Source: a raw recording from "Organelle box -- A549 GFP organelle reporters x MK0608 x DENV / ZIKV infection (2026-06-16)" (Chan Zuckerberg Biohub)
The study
Live human lung adenocarcinoma A549 cells carry one GFP organelle marker and one mCherry virus reporter. Wells are uninfected or infected with dengue or Zika virus, with MK-0608 (an inhibitor of viral genome replication) or its solvent DMSO.

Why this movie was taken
It is one of 16 fields of the Zika plus DMSO condition with this marker, in a collection that also has Zika plus MK-0608 and uninfected wells. Nobody chose it for what it shows. Top left: GFP-TOMM20, mitochondrial outer membrane (maximum projection, perhaps not the cells' whole depth). Top right: label-free phase, one plane. Bottom left: mCherry pAL17, a Zika translocation sensor; from general knowledge, not the record, such sensors are anchored in the endoplasmic reticulum and move into the nucleus when the viral protease cuts them. Bottom right: merge, GFP green, mCherry magenta. Spinning-disk confocal, 0.353 µm per pixel, fluorescence reduced in size, gamma 0.7, fixed contrast; the brightest parts can saturate. Four frames, at 0, 6, 12 and 18 h after the first; filming began a few hours after virus was added, dose not given. Cells can move, divide or detach unseen between frames. Bleaching, drift and focus are uncorrected.

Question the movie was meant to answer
Over 18 h, does the sensor's location or the mitochondria's appearance change in Zika-exposed cells without the antiviral, and in which cells?

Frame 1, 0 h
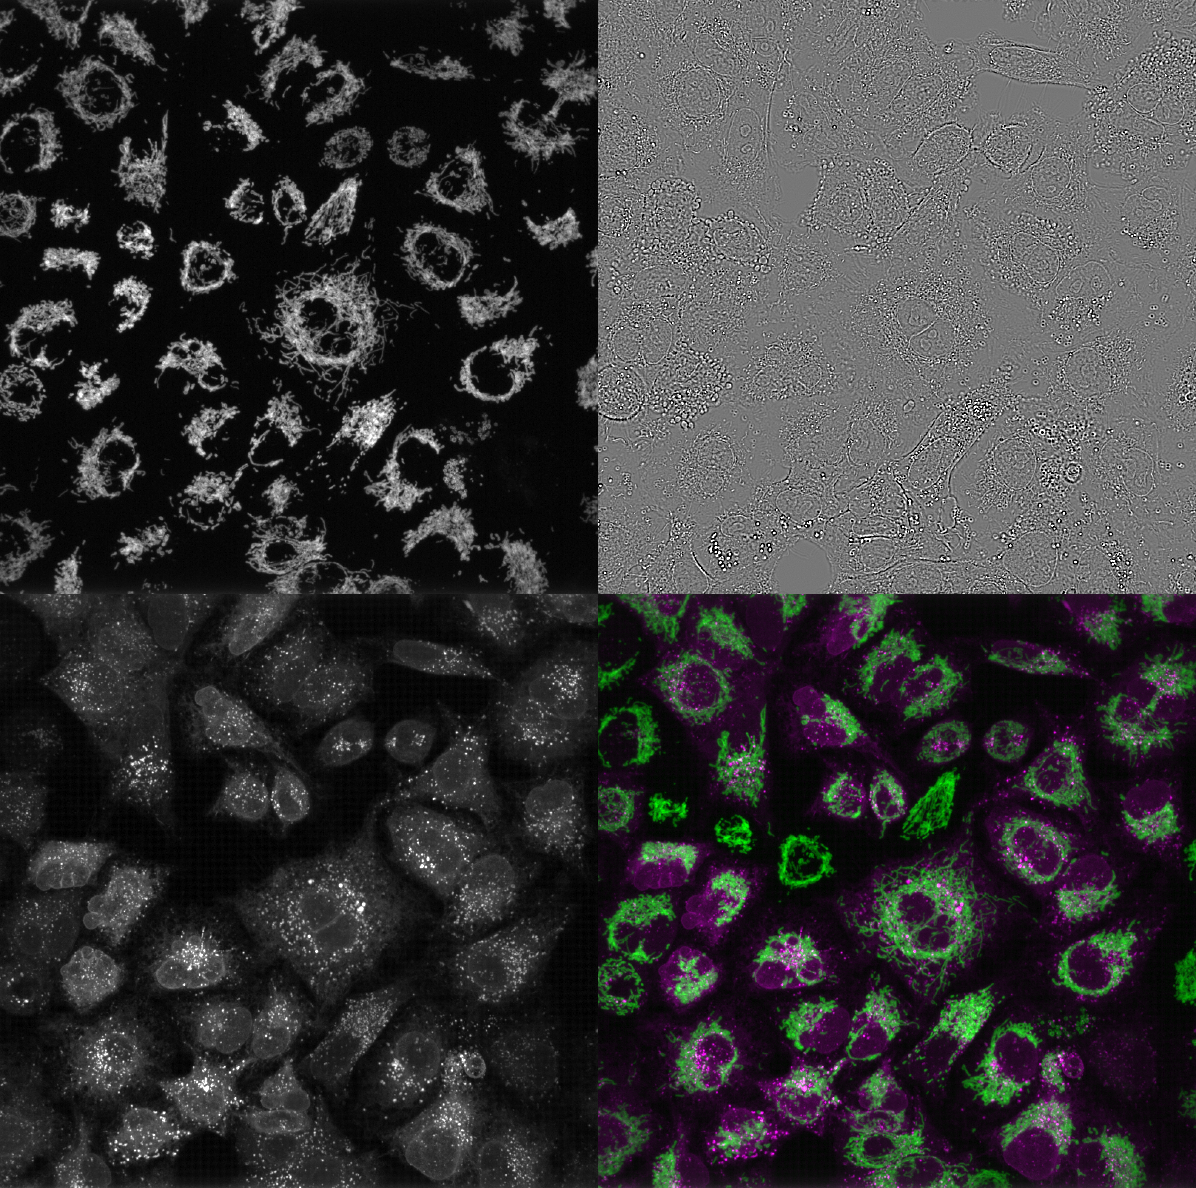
These A549 lung carcinoma cells make ATP and relay innate antiviral signals through their mitochondria, whose outer membrane carries GFP-TOMM20, a receptor of the protein import machinery. Zika virus, in other work, translates its polyprotein at the endoplasmic reticulum, cuts it with its NS2B-NS3 protease and replicates its RNA in remodelled ER membranes. The pAL17 sensor should stay on the ER until that protease releases its mCherry part to enter the nucleus. With only DMSO present, nothing blocks genome replication, so the experiment asks which cells build up protease activity and whether their mitochondria change.

A few hours after virus addition, most cells look healthy: they are spread, with tubular mitochondria packed around or beside the nucleus. One very large cell holds two nuclei side by side and extends long mitochondrial filaments outward. A few cells have shorter, more separate mitochondria, which uninfected cultures also show. Two small neighbouring cells joined at a narrow contact are probably recent daughters, and a rounded cell at the edge of the field may be dividing. The sensor fills the cytoplasm and outlines many nuclei, including lobed ones, as expected if it sits in the ER and nuclear envelope. It also collects in bright puncta, possibly lysosomes, where some red fluorescent proteins are known to accumulate (PMC10085801). Many nuclei are about as bright as their cytoplasm, but uninfected cells look the same, so this is baseline and gives no evidence of cleavage. Some cells with clear mitochondria show almost no sensor, so they cannot report infection.

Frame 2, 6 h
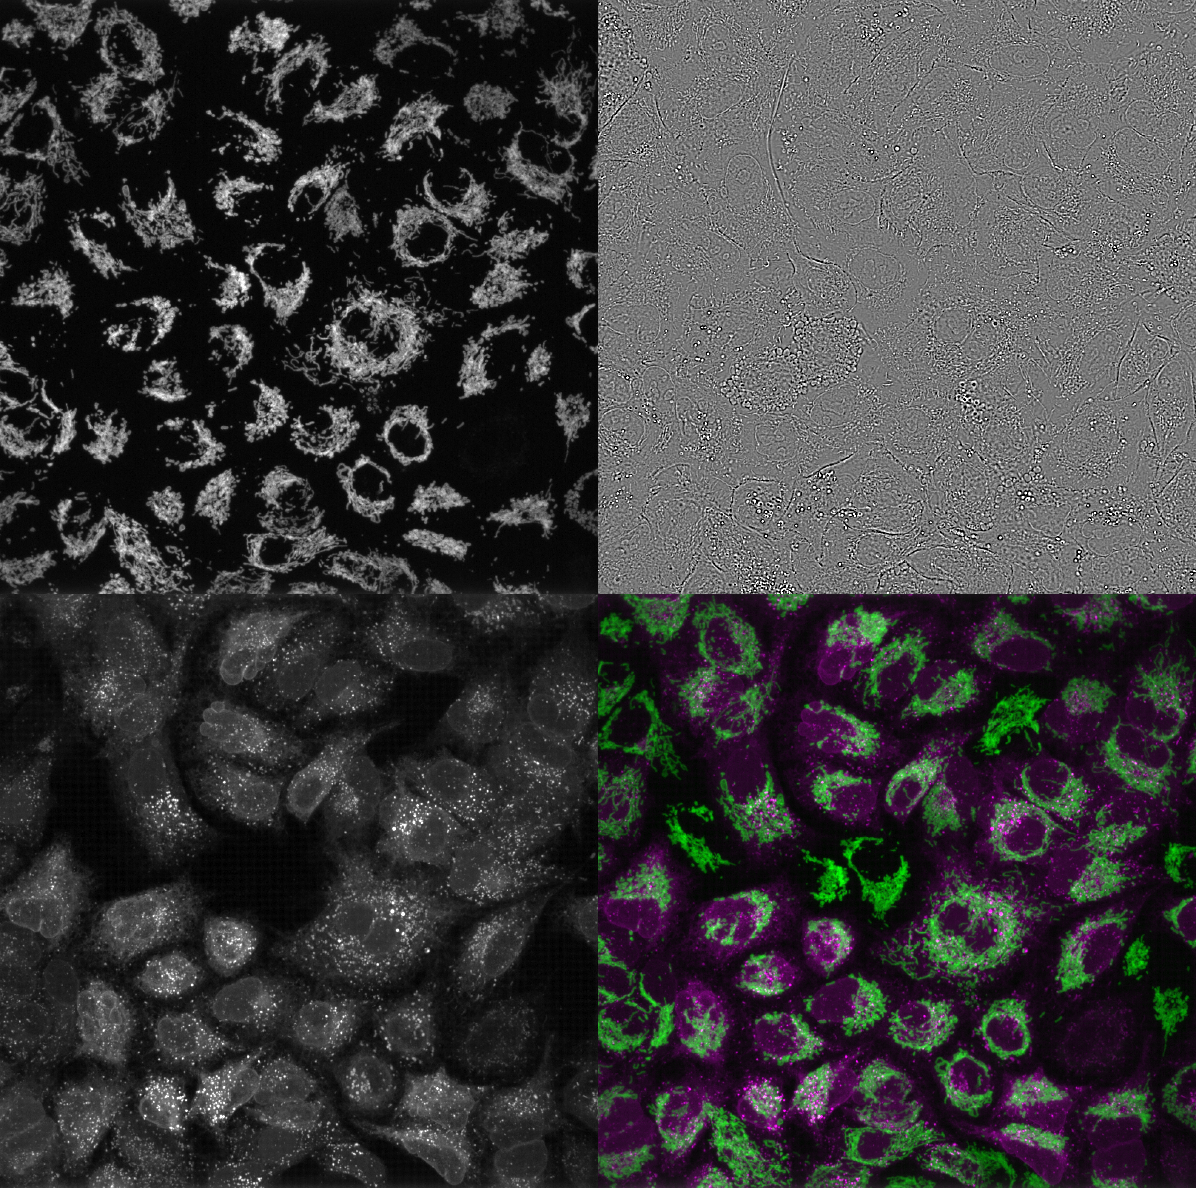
The cells remain attached and have moved extensively, but none has clearly switched to a strongly nuclear sensor. The sensor still outlines many nuclei and lies over them about as brightly as over the cytoplasm, as at 0 h and in uninfected cells, and puncta persist. Any viral protease activity is therefore still too low to separate from baseline; in other work, flavivirus proteins build up over many hours because translation and RNA replication feed each other.

The mitochondria show no general change. Small round fragments still make up about 6% of the mitochondrial area, as at 0 h, and many cells keep tubular rings around the nucleus while others hold short rods, much as before. The giant cell does differ: it has lost much of its radiating network and keeps long filaments mainly on one side. It is retracting or migrating as it does so, and withdrawal of its outer cytoplasm may pull the filaments in without any extra fission. The two rounded neighbours are no longer recognisable in place and may have spread or migrated.

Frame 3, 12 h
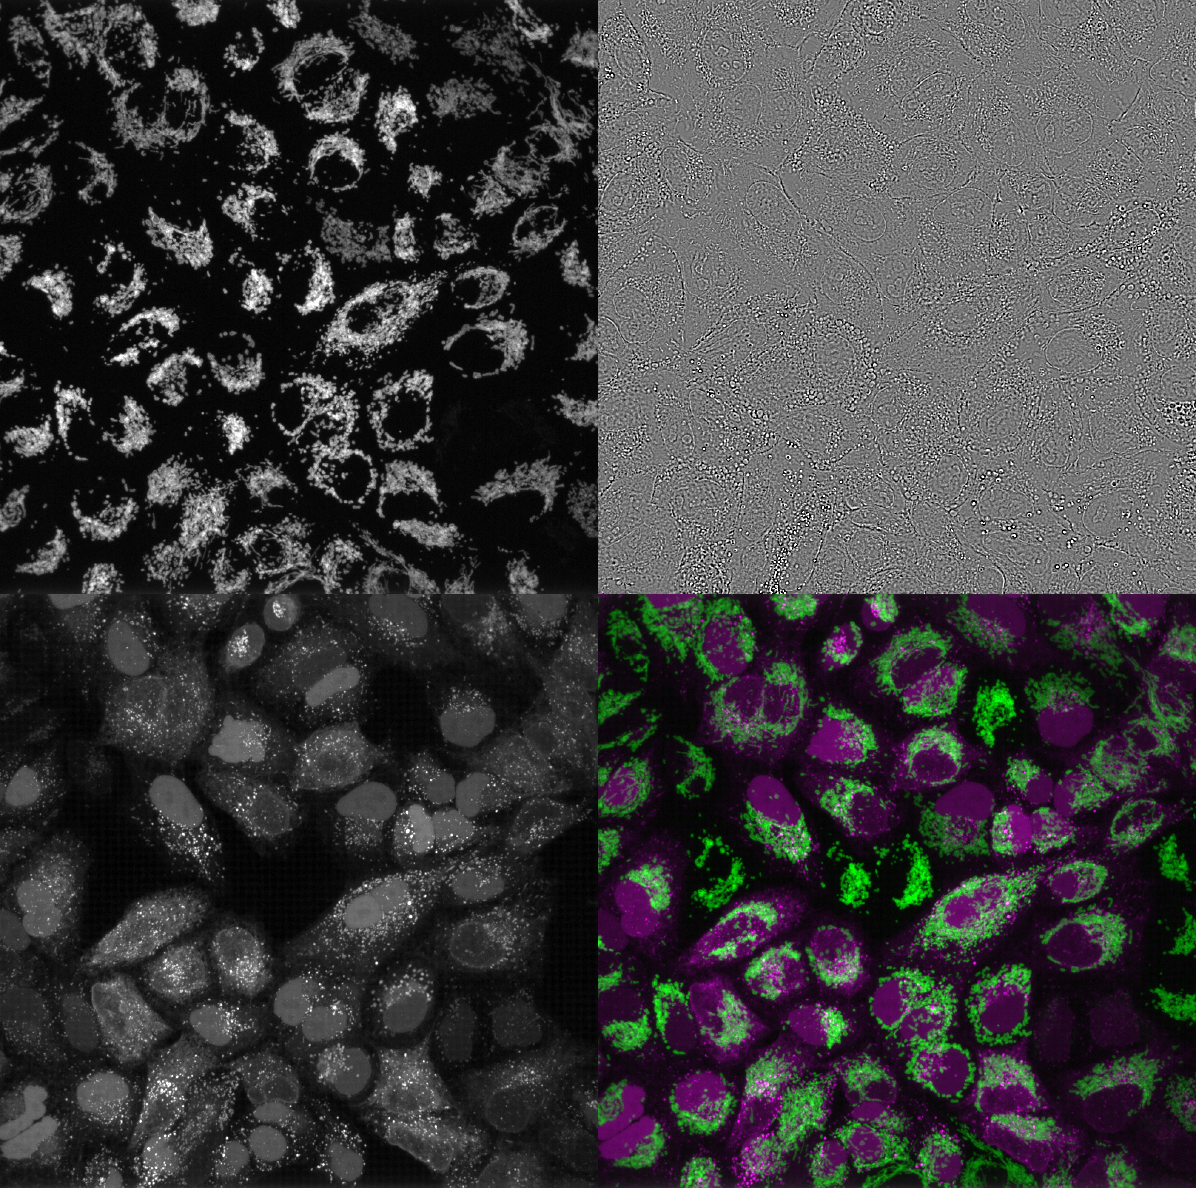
Between 6 and 12 h, the sensor moves into the nucleus in many cells, the first clear sign of Zika protease activity. About 27 nuclei now stand out as smooth, bright discs against dimmer cytoplasm, against at most one at 6 h. In the giant cell, recognisable by its two nuclei, nuclear mCherry roughly triples while the cytoplasm falls to about half, which fits cleaved mCherry being imported better than a general rise in expression. Enough NS2B-NS3 has probably accumulated, through translation and RNA replication: two uninfected fields have no such nuclei at this time, and two Zika fields given MK-0608 have only a few, dimmer ones. With a similar ER-anchored reporter, dengue-infected cells began to switch about 8 h after infection (PMC9640912). Neighbouring cells that keep the sensor cytoplasmic may be uninfected or at an earlier stage.

The mitochondria now fragment across the field, small round fragments rising from about 6 to 9% of the mitochondrial area. A cluster of cells with nuclear sensor has beaded mitochondria strung around its nuclei, and the giant, now elongated, has lost its long filaments. Excess fission or swelling would explain this; Zika causes Drp1-dependent fission in trophoblast cells (PMC10539660). Uninfected and MK-0608 fields imaged the same way show no such rise, so light stress or crowding alone is unlikely. The link to cleavage is still loose cell by cell: some cells with a bright nucleus keep a tubular network, while sensor-poor cells, whose infection is unreadable, also fragment.

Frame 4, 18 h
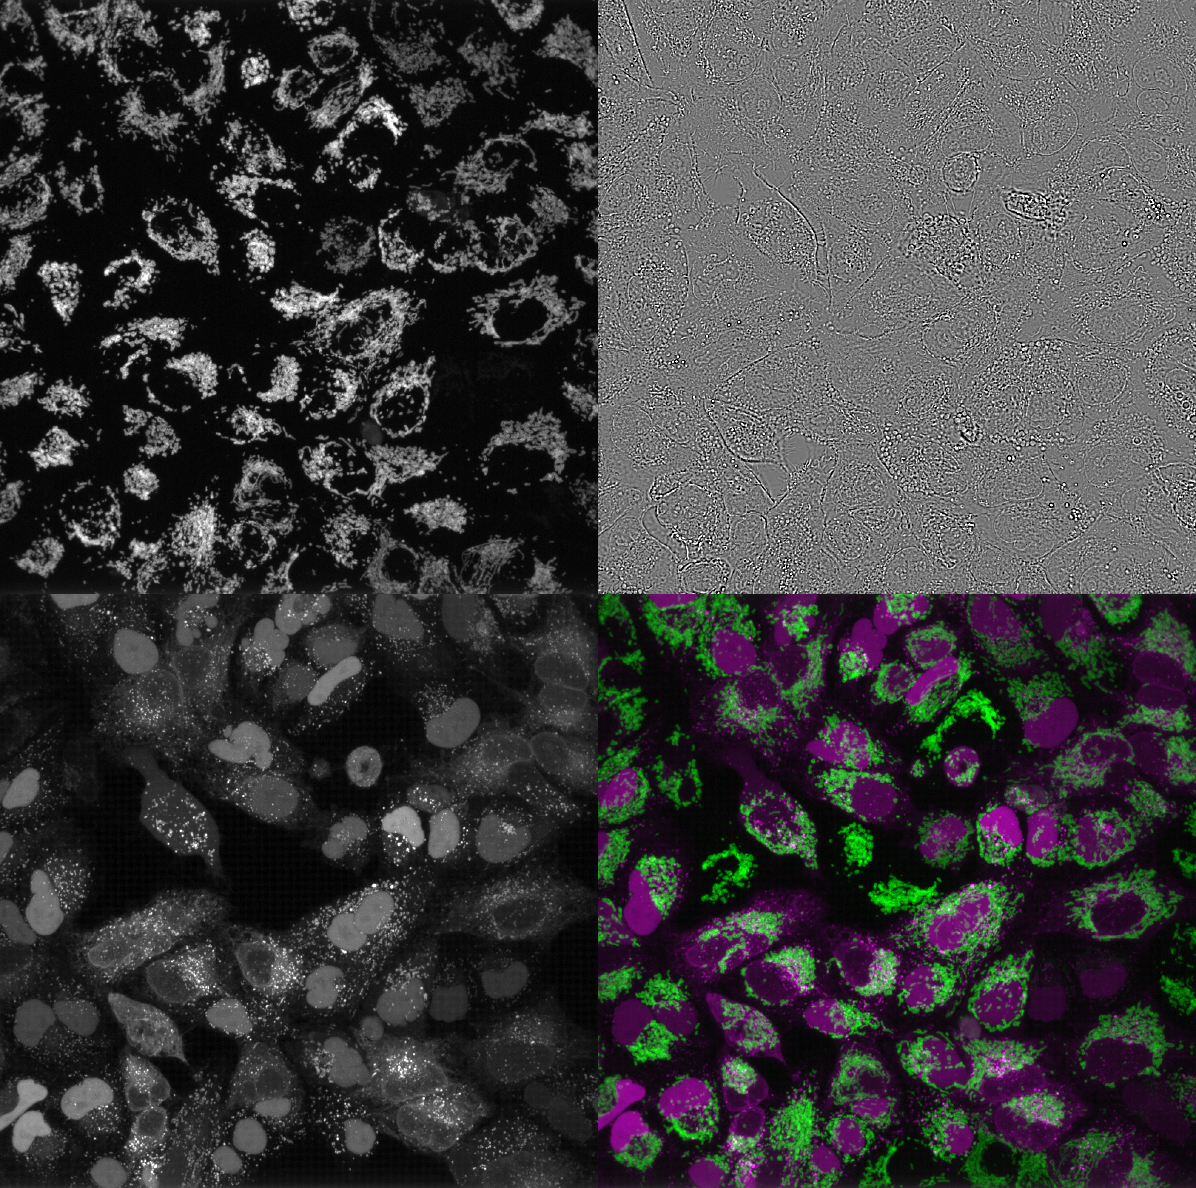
Zika protease activity has probably kept rising: most nuclei that already held cleaved sensor at 12 h are brighter, commonly by 40 to 60% and by about a fifth in the large two-nucleus cell, and a few more cells have joined them. Several bright nuclei are notched or lobed, but the sensor outlined lobed nuclei at 0 and 6 h too, and uninfected cells have them, so this shape is not evidence of viral replication. Other cells still keep the sensor cytoplasmic around a darker nucleus, so infection remains unsynchronised or incomplete.

The mitochondria stay fragmented overall, with small round pieces still about 8% of the mitochondrial area. The large cell is an exception: its beads have given way to short rods and tubules even as nuclear sensor rose, so its network probably remodelled in both directions, or focus exaggerated the beading. Thick, separate mitochondria persist in sensor-poor cells; these cells may be infected without being able to report it.

In one contracted, spindle-shaped cell, mCherry now spreads evenly through the whole cell with no nuclear boundary, where a cell with a bright nucleus stood at 12 h. If it is the same cell, its nucleus has probably released the cleaved sensor, as happens when the envelope opens in mitosis or fails in a dying cell. A rounded cell with mCherry throughout except for a dark centre could likewise be dividing or dying. Compact, refractile bodies nearby carry hazy TOMM20 and are probably early cell death.

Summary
Zika RNA is translated and copied at the endoplasmic reticulum. The viral NS2B-NS3 protease made there should release mCherry from pAL17, so nuclear entry reports protease activity. At 0 and 6 h, A549 cells hold the sensor in cytoplasm, around the nucleus and in puncta, as uninfected cells do; no nucleus is clearly switched. By 12 h, about 27 nuclei are smooth, bright discs. By 18 h most of these are brighter and a few others have joined, while some cells remain cytoplasmic. A delay followed by a rise fits viral protein building up through replication, with cells at different stages.

The mitochondria, marked by TOMM20, are mostly tubular at 0 h and little changed at 6 h, except that the large two-nucleus cell draws in its long filaments. They fragment across the field by 12 h, when the sensor switches, and remain fragmented at 18 h. The large cell has rods and tubules again at 18 h while its nuclei stay bright, so its network probably remodelled in both directions. Most cells stay attached. At 18 h compact, refractile bodies suggest limited death, and a rounded cell could be dividing or dying.

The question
Yes for the sensor, and probably for the mitochondria. Many, but not all, sensor-expressing cells gain nuclear mCherry between 6 and 12 h, and the contrast grows by 18 h. Uninfected fields never show this. Two Zika fields with MK-0608 show few switched nuclei at 12 h (3 and 8, against 27 here) but many by 18 h (24 and 19, against 30), so the inhibitor delays and weakens the switch without abolishing it; translation of incoming genomes or incomplete inhibition could explain that. Small round mitochondrial fragments rise from about 6% of mitochondrial area at 0 and 6 h to 8 to 9% at 12 and 18 h. A second Zika plus DMSO field rises too, whereas uninfected and MK-0608 fields stay nearly flat. This fits fragmentation that depends on viral replication, as Zika causes in trophoblast and neural cells (PMC10539660, PMC7785723), and makes light stress or crowding alone unlikely. The effect is small, comes from one well per condition, and does not match the sensor cell by cell: some switched cells keep tubules and sensor-poor cells also fragment. Six-hour gaps prevent tracking most cells.

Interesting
1. Switched nuclei often sit in touching pairs or small groups at 12 and 18 h. Some pairs are one cell with two nuclei, like the large cell, which has two from the start. Elsewhere infected cells may have divided, or virus may have spread locally, but crowding could produce this by chance. Moderately sure of the grouping, unsure of the cause. Frequent imaging with lineage tracking, spatial statistics and a neutralising antibody added after entry would separate these.

2. Mitochondria also fragment in sensor-poor cells, and in the Zika plus DMSO fields more than in the controls. These cells may be infected but unable to report it, or bystanders responding to signals such as interferon from infected neighbours. Moderate confidence in the change, low in the cause. Staining for viral envelope protein or double-stranded RNA after the last frame, with interferon signalling blocked in parallel wells, would tell them apart.

3. At 18 h, mCherry fills one contracted cell evenly with no nuclear boundary, where a cell with a bright nucleus stood at 12 h. Its nucleus may have released the cleaved sensor because the envelope opened for mitosis or failed during death. Low to moderate confidence, because the cell was not tracked. Imaging every few minutes with a DNA dye and a caspase reporter would decide.

